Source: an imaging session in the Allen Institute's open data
# Deep visual cortex turns its gain up and down from one second to the next

A mouse sits still while the same photograph flashes again and again. Nothing seems to change, yet the excitatory cells deep in its primary visual cortex answer some flashes strongly and others weakly. In this session part of the difference could be read from the eye. Flashes that arrived while the pupil was widening drew responses nearly 1.8 times as large as flashes that arrived while it was narrowing. The size of the pupil at that moment, the usual measure of arousal, predicted almost nothing. In proportion, this swing inside quiet rest was about as large as the difference between resting and running.

Widening, running and a change of picture also had something in common. Each acted most on the later part of the response, after the first wave of activity had arrived.

## The circuit and the experiment

Primary visual cortex receives signals from the eyes by way of the thalamus. Each of its excitatory cells responds to particular patterns in a small part of the scene. How strongly it responds also depends on neighbouring excitatory cells, on local inhibitory cells, and on axons from elsewhere that release noradrenaline or acetylcholine as the animal's state changes.

The Allen Institute imaged 150 excitatory cells in a four-month-old female mouse. They lay 375 µm below the surface, probably in upper layer 5, an output layer, close to its border with layer 4. The cells made GCaMP6f, a protein that brightens when they fire. Responses are given as percentage rises in brightness, after removing the glow of the surrounding mesh of axons and dendrites, the neuropil. A few results use firing estimated from the sharp rises in brightness, a measure that misses small signals and tends to give larger ratios.

The mouse had learned to lick for water when a picture changed, but on this day the spout was withdrawn. It watched eight photographs that it had met in only one earlier session. For an hour, a picture appeared for 250 ms every 750 ms. The picture changed 355 times, and 187 flashes were skipped. Five minutes of grey screen came before and after, and a 30-second film played ten times at the end. The mouse was still for 82% of flashes and broke into 44 runs, typically lasting six or seven seconds.

All measurements below come from this one session. Results from other work are named as such.

## A few dependable cells and many occasional ones

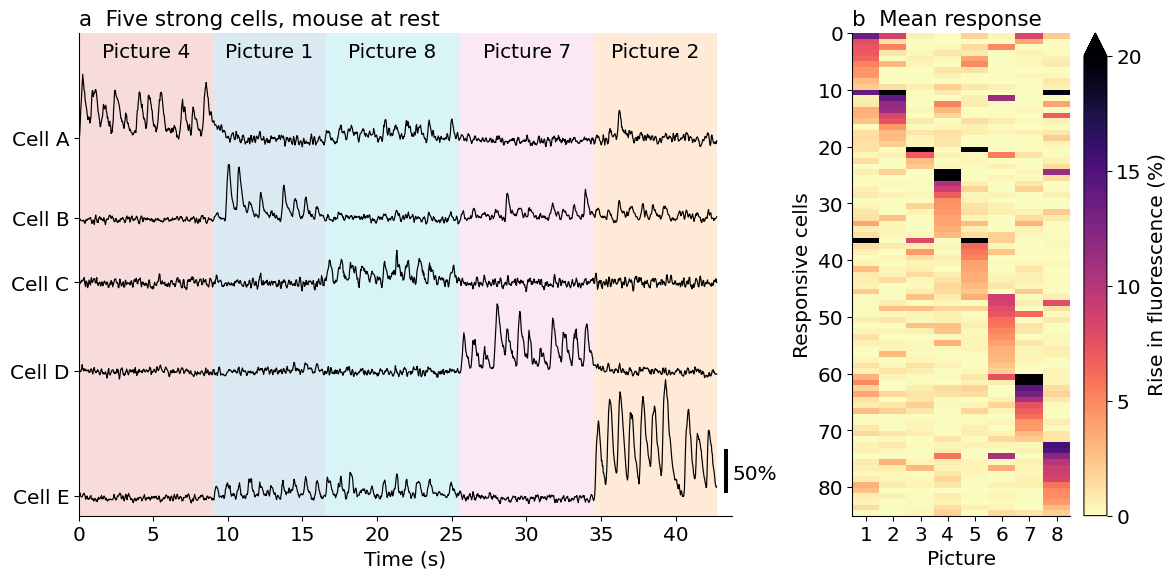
The cells began to brighten about 70 ms after a picture appeared, and they were selective. Eighty-five of the 150 responded consistently to at least one picture, with an average rise above 2%, and 68 of those responded to only one or two. Each picture recruited between 10 and 24 cells.

The work was shared unequally. Fifteen cells supplied 41% of the summed response. Four cells answered more than 90% of the flashes of their best picture, whereas the typical responsive cell rose clearly above noise on only 17%. From one flash, a classifier reading the population identified the picture 95% of the time on held-out trials, against 13% with shuffled labels. The fifteen strongest cells reached 91% alone, but the other 135 still reached 86%.

Most of the remaining cells were visual too. Of the 65 that fell below the 2% bar, about half gave a faint but consistent response to some photograph, and 48 responded repeatably to the film. The likely explanation is that each cell needs a close match between the scene and its preferred pattern, and eight still pictures offer few matches.

## At rest, gain goes with the direction of the pupil

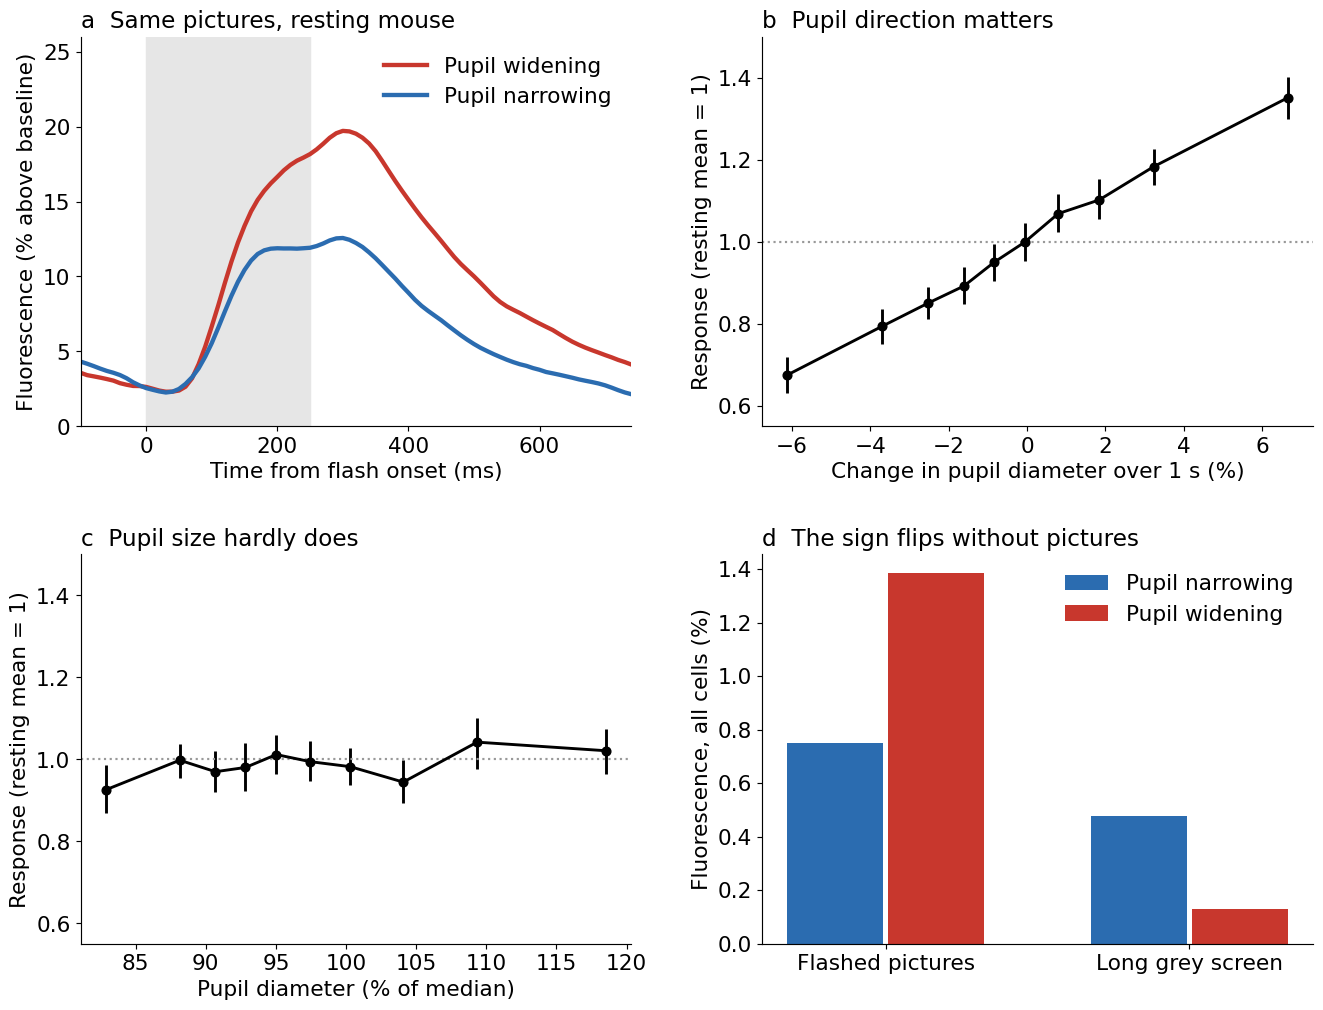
Gain here means the summed response of the cells that a picture drives, with their resting average for that picture set to 1. When the resting mouse's pupil widened by more than 3% over the second around a flash, gain was 1.29. When it narrowed by as much, gain was 0.73. These cases made up 16% and 20% of resting flashes, and between them the relation was smooth and nearly straight (panel b). Across 3,539 resting flashes, gain correlated at 0.41 with the change in diameter, where time-shifted records gave at most 0.06. It correlated at only 0.05 with the diameter itself.

Nearly all of the 85 responsive cells leaned the same way, 62 of them significantly. The consequence for the code was large: the classifier misidentified 13% of pictures during narrowing and fewer than 1% during widening. The state was also brief. One flash earlier or later, only 750 ms away, the difference had all but vanished, and two flashes away it had weakly reversed.

The effect appeared for all eight pictures and in every quarter of the hour. It remained when the wheel, the gaze and the brain were all steady (1.28 against 0.75). Extra light through the pupil cannot explain it, because widening pupils were slightly smaller at the moment of the flash than narrowing ones. The eye reported the state late, however. About three quarters of the pupil's movement came after the flash had begun, and movement just before the flash predicted the response only weakly (correlation 0.11). Pupil change accounted for only 16% of the flash-to-flash variation on held-out trials, and unmeasured movements such as whisking may have accompanied it.

On the long grey screen the relation reversed (panel d). There the cells were quieter during widening, with a correlation of −0.25, and both grey periods showed it. Their estimated firing fell to roughly half of its level during narrowing. The same sign from the eye therefore marked stronger responses to pictures and weaker spontaneous activity. The reversal seems to need a sustained blank, because during single skipped flashes widening still went with slightly more activity.

Other work suggests a mechanism. In the upper layers, responses grow during dilation, while VIP interneurons are excited and the somatostatin interneurons that they inhibit are suppressed (Reimer and colleagues, 2014). That would briefly release excitatory cells from inhibition. Noradrenaline axons in visual cortex track the rate of pupil change, whereas acetylcholine axons follow its size more closely, though both are active during brief dilations (Reimer and colleagues, 2016). The pattern here fits short pulses of noradrenaline, although neither transmitter was measured.

## Running acts like a switch

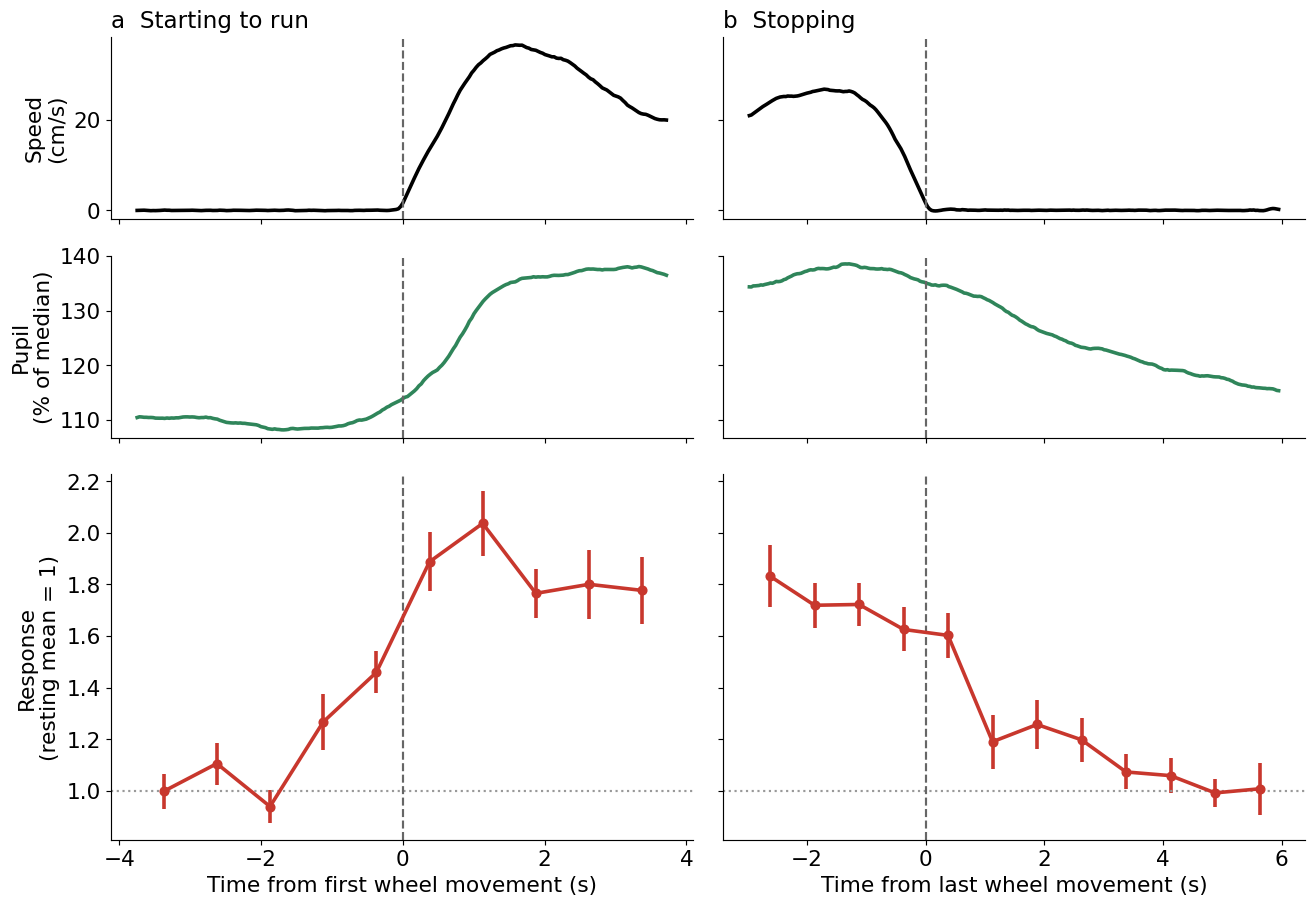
Running raised gain to 1.82 (95% interval 1.74 to 1.91), and 72 of the 85 cells responded more. Speed made no difference: gain was 1.83 below 20 cm/s and 1.84 above 30 cm/s. It was the same in both halves of the hour and barely changed when gaze was matched. Nor did a large pupil explain it. With the pupil 20 to 35% wider than its median, gain was 1.93 during running and 1.05 during rest.

Running amplified what the cells saw and seemed to do little alone. Over the 17 seconds of film that the mouse saw in both states, running multiplied the rise in brightness by 2.4. It multiplied estimated firing by 3.5, compared with 2.8 for the photographs. On the grey screen, estimated firing did not rise at all, though the mouse ran there for only 41 seconds.

Most of the boost ended with the run. About one second after a stop, gain had dropped to 1.19 while the pupil was still 32% wider than its median (panel b). That small remainder lingered until about three seconds after the stop.

Acetylcholine is a plausible cause. Its axons in visual cortex signal whether a mouse is moving more than how fast, and stimulating them strengthens responses in layer 5 but not in layer 2/3 (Yogesh and Keller, 2024). One result fits less well. Those axons have been reported to quieten slowly after a run, along with the pupil (Reimer and colleagues, 2016), and the gain here fell faster than the pupil did.

## The cells are amplified before the first step

The rise in gain began before the wheel turned (panel a above). On 32 occasions the mouse set off after at least four seconds of stillness. The last response completed before the wheel moved already had a gain of 1.46, more than half of the way to the running level. It exceeded the responses of a few seconds earlier in 26 of the 32 starts. Two seconds before the start, gain was still ordinary.

The eye and the brain often shifted in the last half second, probably as the mouse prepared to move. Yet the rise was just as large in the 15 starts with no detectable shift of the brain beforehand, and it remained when picture changes were left out. The pupil had begun to widen too, but similar widenings during rest brought a gain of only 1.15. Most widenings led nowhere: only 6% were followed by a run within three seconds.

Feedback from stepping cannot explain a rise that comes first. More probably, a central arousal signal reaches the cortex up to a second before the wheel turns. One guess is that the flickers of gain at rest are small versions of the same event, and that some of the largest end in a run.

## Repetition trims the late part of the response

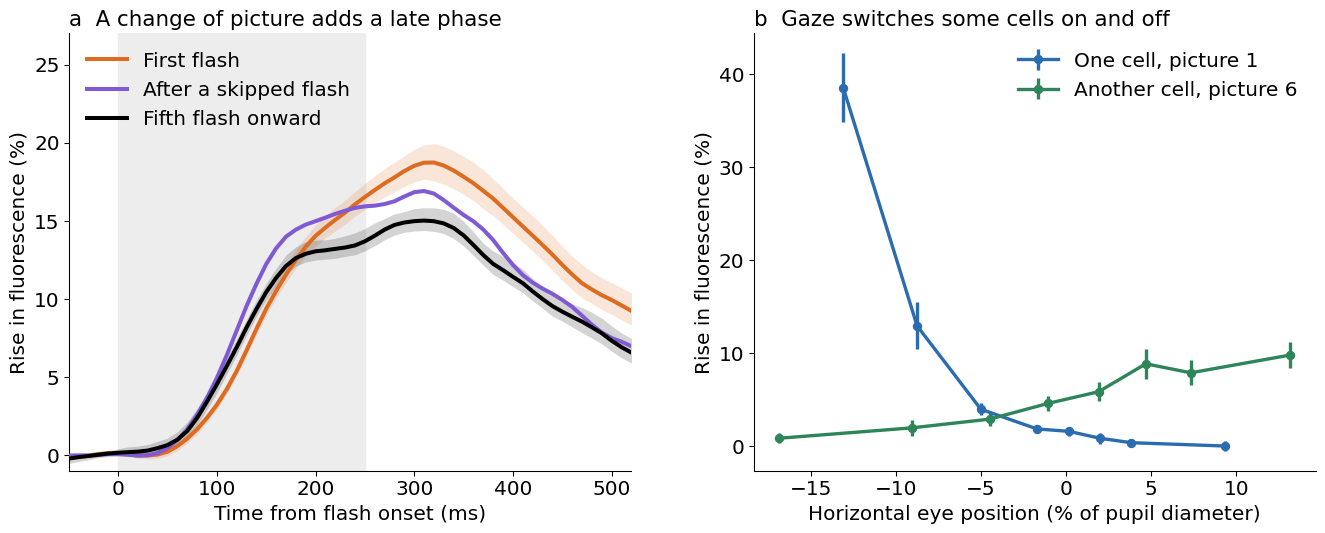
The first flash of a changed picture drew a larger response than later repeats, even with no reward at stake. It was about 1.2 times as large once the fading glow of the previous flash is removed, as in panel a, and 1.4 times otherwise. The timing was less expected. In the 46 cells with responses above 5%, the first flash had no advantage at 130 ms. It reached between 0.83 and 1.0 times the repeat response, again depending on how that glow is counted.

The two responses then parted. On repeats, the rise slowed sharply at about 170 ms, while the picture was still on the screen. On first flashes it continued. Between 130 and 300 ms the cells gained 11.7 percentage points on a first flash and 6.8 on a repeat. Forty of the 46 cells showed this extra growth, and it persisted when the pupil was steady.

A pause did something different. After a skipped flash, the same picture drew an early response 16% larger, but the later growth stayed at 7.2 points. Extra rest thus strengthened the first wave, whereas a different picture strengthened the late phase. State also favoured the late phase. Running multiplied the response by 1.4 early and 1.8 late, and widening compared with narrowing gave nearly the same two figures. Electrical recordings likewise show that running makes transient responses more sustained (Horrocks and colleagues, 2024).

A reasonable guess is that the first wave reflects incoming drive, and the late phase reflects local excitation held in check by delayed inhibition. Repetition would tighten that check and arousal would loosen it. The early phase was spared only in the strong cells, however. Weaker responses were already about 1.2 times larger on first flashes at 130 ms. The surrounding neuropil favoured first flashes by a factor of 1.9, more than the cell bodies did, and it did so from the start. Estimated firing, which includes some neuropil, also gave first flashes an early advantage (1.8, against 2.3 late). The late bias is therefore better established than a wholly untouched early phase.

## Gaze changes which cells answer

The mouse made about 190 quick sideways eye movements during the hour, typically shifting the pupil by a fifth of its own diameter. In 21 of the 85 responsive cells, the resting response depended on where the eye pointed. Time-shifted eye records produced at most one such cell. Ten preferred one side and eleven the other, so the population's total response was the same on both sides. The most extreme cell rose by 38% to its picture at one end of the eye's range and not at all at the other (panel b above).

The probable cause is simple geometry: turning the eye slides a different piece of the photograph over each cell's receptive field. This can pass for an effect of behaviour, because the eye also shifted to one side during runs. Six cells lost more than half of their response during running, and five of them preferred the opposite gaze. Eye position explained about 40% of the six cells' loss. The rest may be true suppression.

## Driven cells fluctuate together, near or far

Position said nothing about preference. Among responsive cells more than 20 µm apart, similarity of picture preference was unrelated to distance (correlation −0.01), and 12% of pairs shared a best picture, about what chance gives. Closer pairs were more alike, but their light can mix.

Strong cells that preferred the same picture rose and fell together across its repeats. The average correlation over 121 pairs was 0.20, and it was as high beyond 200 µm as within 100 µm. Sharing a favourite added little, though. Cells with different favourites correlated at 0.17 on a picture that drove them both. Allowing for pupil change lowered the 0.20 only to 0.16, but allowing also for the response of the other driven cells lowered it to 0.09. On the grey screen the pairs were uncorrelated, but they had little to share there, since their estimated firing was about 2% of what their best picture drew.

More than half of the shared fluctuation therefore looks like a common gain, which the pupil reports only in part. A few pairs were much more tightly linked. The tightest lay about 170 µm apart and correlated at 0.66 during their picture. Cells with similar responses are known to connect preferentially (Ding and colleagues, 2025), which could produce such pairs. So could a shared input.

## A few cells prefer an empty screen

The population did not announce a missing picture. During skipped flashes, its estimated firing fell to about half of its level on the long grey screen. Only two of the 150 cells brightened significantly. Both climbed slowly through the gap, by about 2%, and fell when the next picture came.

One of those two was also about six times more active on the long grey screen than during the pictures. Three other cells, none driven by any picture, were 7 to 31 times more active on grey, and they preferred it both before and after the hour of flashes. The likeliest reading is that the stream of pictures keeps such cells inhibited and a gap lets them recover. Their activity need not involve any expectation of the missing flash.

## What this session adds up to

In this patch of cortex, the picture and the direction of gaze shaped which cells answered. The animal's state over the surrounding second helped set how strongly they answered, from 0.73 of the resting average during pupil narrowing to 1.82 during a run. Even in quiet rest, gain moved quickly along a continuous range. At one end the picture could be read from these 150 cells almost perfectly, and at the other one flash in eight was misread. Whether the mouse sees better in the good moments remains open, since it had no task that day. So does the question of whether the same holds at other depths or for long-familiar pictures.

